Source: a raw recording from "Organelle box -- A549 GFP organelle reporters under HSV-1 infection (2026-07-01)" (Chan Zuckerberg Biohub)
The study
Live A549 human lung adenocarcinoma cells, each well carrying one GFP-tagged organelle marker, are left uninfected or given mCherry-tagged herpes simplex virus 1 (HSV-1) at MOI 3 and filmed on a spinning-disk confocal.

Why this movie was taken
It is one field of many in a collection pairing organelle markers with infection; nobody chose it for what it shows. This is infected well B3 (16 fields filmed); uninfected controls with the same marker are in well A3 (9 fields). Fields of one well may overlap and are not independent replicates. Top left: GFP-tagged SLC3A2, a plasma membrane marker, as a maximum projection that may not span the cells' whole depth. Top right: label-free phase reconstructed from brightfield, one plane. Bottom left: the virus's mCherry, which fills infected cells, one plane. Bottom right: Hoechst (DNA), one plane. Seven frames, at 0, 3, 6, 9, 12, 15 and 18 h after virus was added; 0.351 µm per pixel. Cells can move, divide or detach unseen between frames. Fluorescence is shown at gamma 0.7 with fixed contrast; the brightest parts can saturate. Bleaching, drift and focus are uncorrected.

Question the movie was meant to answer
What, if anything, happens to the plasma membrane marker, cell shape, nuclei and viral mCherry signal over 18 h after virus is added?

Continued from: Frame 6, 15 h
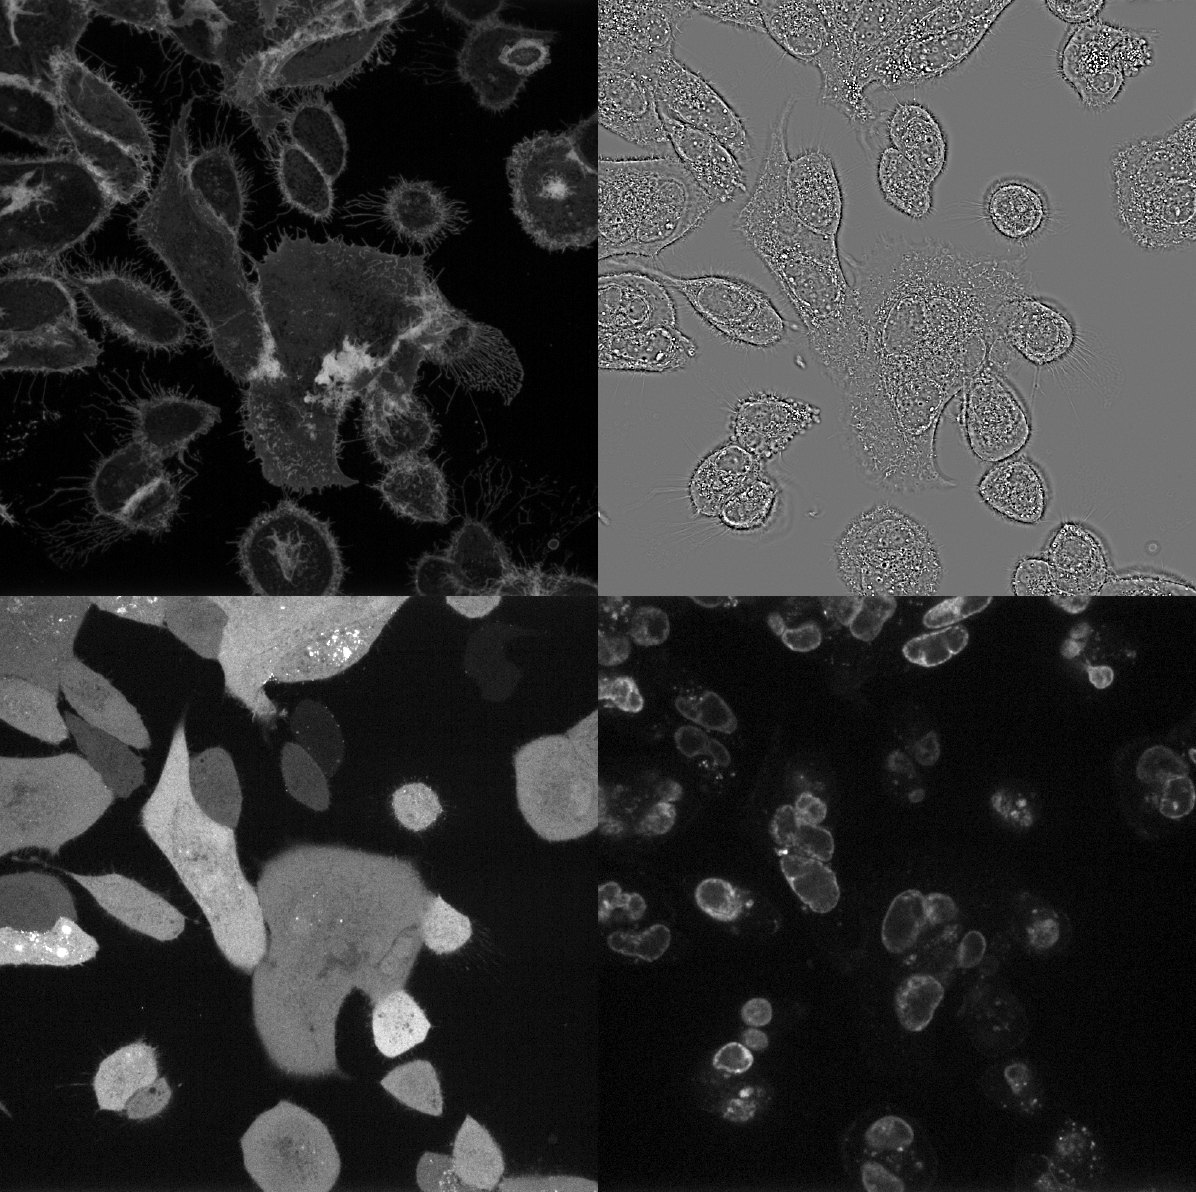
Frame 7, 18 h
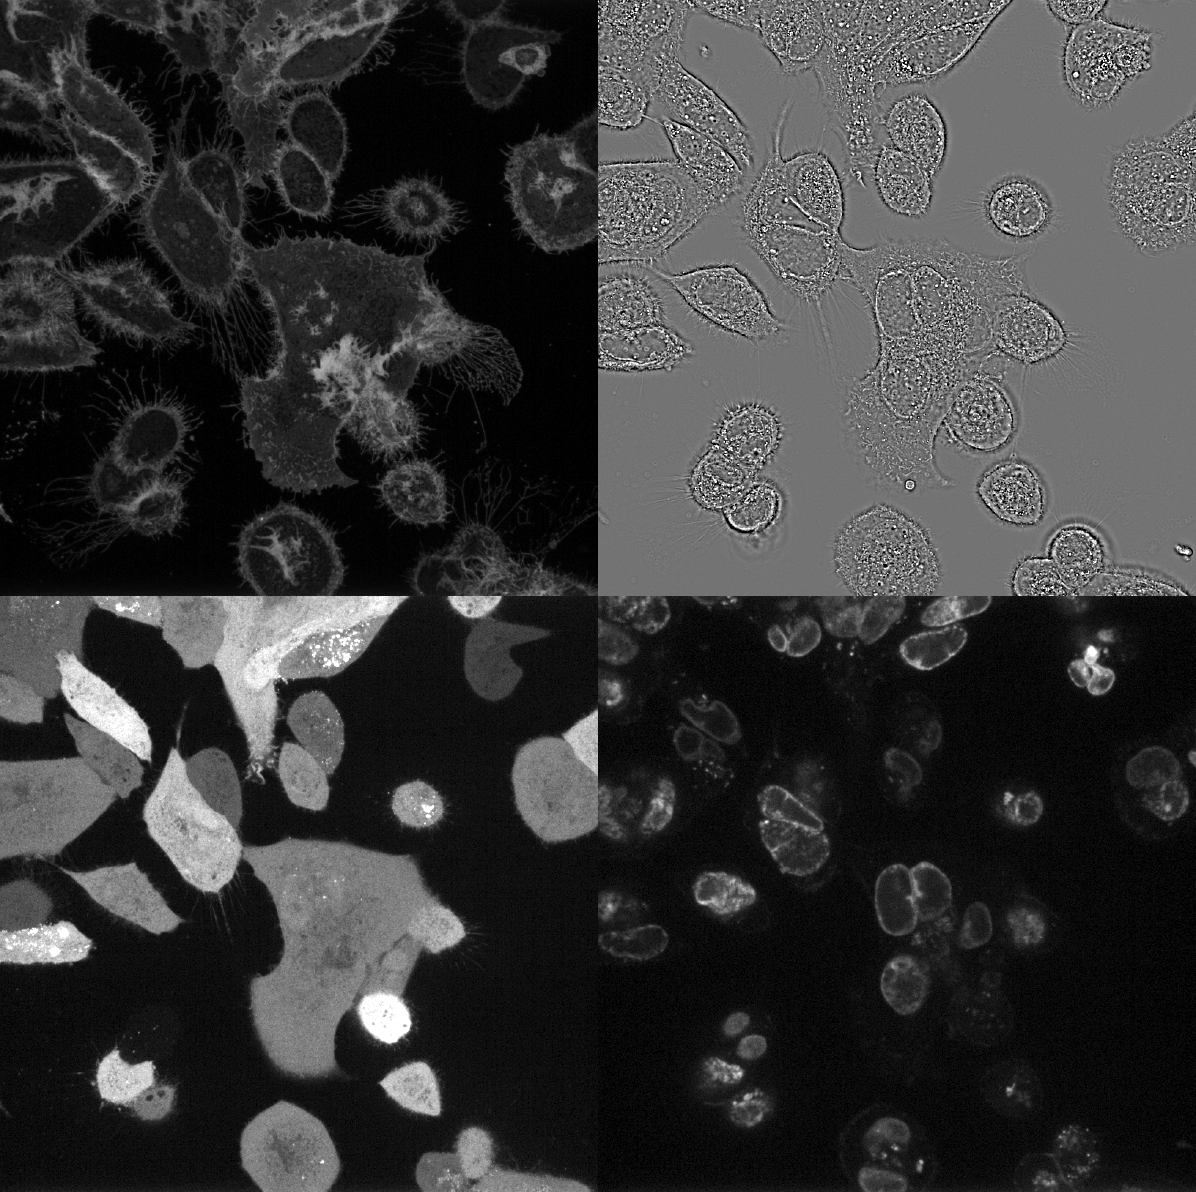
Contraction now reaches one of the fused-looking cells, while viral protein keeps accumulating unevenly. The two-nucleus elongated cell pulls its long end away from the central mass, leaving a fan of SLC3A2-positive retraction fibres; its touching, rim-stained nuclei now lie face to face along their length. Two nuclei in the still-spread central mass remain pressed together, as they have been since 9 h, and both now show sharp chromatin rims around dark interiors. In contrast to the contracting cells, the bright upper-sheet cell extends its mCherry-filled process roughly 20 µm further, so infection has not abolished protrusion.

mCherry rises strongly in the rounded cell beside the mass and in a spindle-shaped upper-sheet cell, and late starters such as the paired cells partly catch up. Sharp mCherry steps persist at several contacts, including around the puncta-rich upper cell, so touching an infected cell does not ensure fusion.

The formerly blebbed cell rounds while almost mCherry-negative. SLC3A2 patches spread over the central mass and outlines remain; overall signal barely changes in this interval, so the earlier loss is not continuing at its first pace. Most cells remain attached. Uninfected fields at this time are nearly confluent, with bordered cells, unrimmed nuclei and some mitoses, which ties the collapse and rimmed nuclei to the infected well.

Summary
HSV-1 infection accompanies the collapse of a flat epithelial sheet into contracted cells and a few probable syncytia, at very different rates from cell to cell. At 0 h SLC3A2 outlines spread cells with no mCherry above background. By 6 h many cells have pulled in their margins, leaving SLC3A2-positive retraction fibres, while only several show faint mCherry. SLC3A2 signal over the cells has also fallen by about a third, so adhesion loss, contraction and surface dimming begin before abundant reporter.

One faintly positive cell shows chromatin rimming dark nuclear spaces at 6 h, and several do by 9 h. In other work, growing replication compartments push chromatin outward in this way [PMC6832731]. At 9 h mCherry is widespread and one elongated cell holds two nuclei in evenly labelled cytoplasm. A central mass has lost internal borders, and its two main parts brighten in step by 12 h, unlike touching neighbours.

From 12 to 18 h mCherry keeps rising unevenly and late cells become positive, by slower or secondary infection. SLC3A2 patches enlarge and more cells round, though one bright cell extends a process. Most cells remain attached.

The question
This movie answers much of it. SLC3A2 stays at the surface but falls to about half its starting mean signal, mostly by 6 h, and collects in bright patches (9 to 18 h). Three uninfected fields lose at most about a sixth, so bleaching is not the main cause; real loss or geometry of rounded cells in the projection could be. Cells retract and round from 6 h, some earlier, and cell cover falls from about three quarters to half of the field; uninfected fields instead grow to near confluence. Nuclei become rim-stained from 6 to 9 h, a pattern not evident in the uninfected fields examined, though irregular and paired nuclei existed at 0 h in both. mCherry is absent at 0 and 3 h, faint at 6 h, widespread at 9 h and strong but uneven by 18 h; controls stay dark. Other infected fields show the same collapse, dimming and rims, but all come from one well per condition. With 3 h sampling, fusion is inferred rather than seen, and HSV-1 clinical isolates rarely form syncytia [PMC13556964].

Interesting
1. Rounding may be reversible through fusion. Blebbed, rounded cells at 6 h occupy the region where a spread mass lies at 9 h, so they may have been absorbed. Confidence is low to moderate. Mixing differently labelled cells and filming every few minutes, with fusion-blocking antibody, would test it.

2. Branched SLC3A2 patches may be junctional membrane retained after fusion, or an internal compartment. The central patch appears where cells met at 9 h and grows by 18 h, yet the isolated vesicle-filled cell had internal SLC3A2 at 0 h and uninfected cells also carry patches. The growth is clear, but its cause is not. Z-stacks, surface antibody on unpermeabilised cells and endosome markers would separate these.

3. Contraction, SLC3A2 loss and reporter are loosely coupled: some cells round before detectable mCherry, dimming is nearly complete before mCherry spreads, and the formerly blebbed cell stays almost negative at 18 h. This could reflect early viral proteins, such as pUL56, which removes other solute carriers from the surface [PMC7539533], low expression or bystander stress. The mismatch is fairly certain. ICP4 staining of the same cells and UV-inactivated virus would test it.

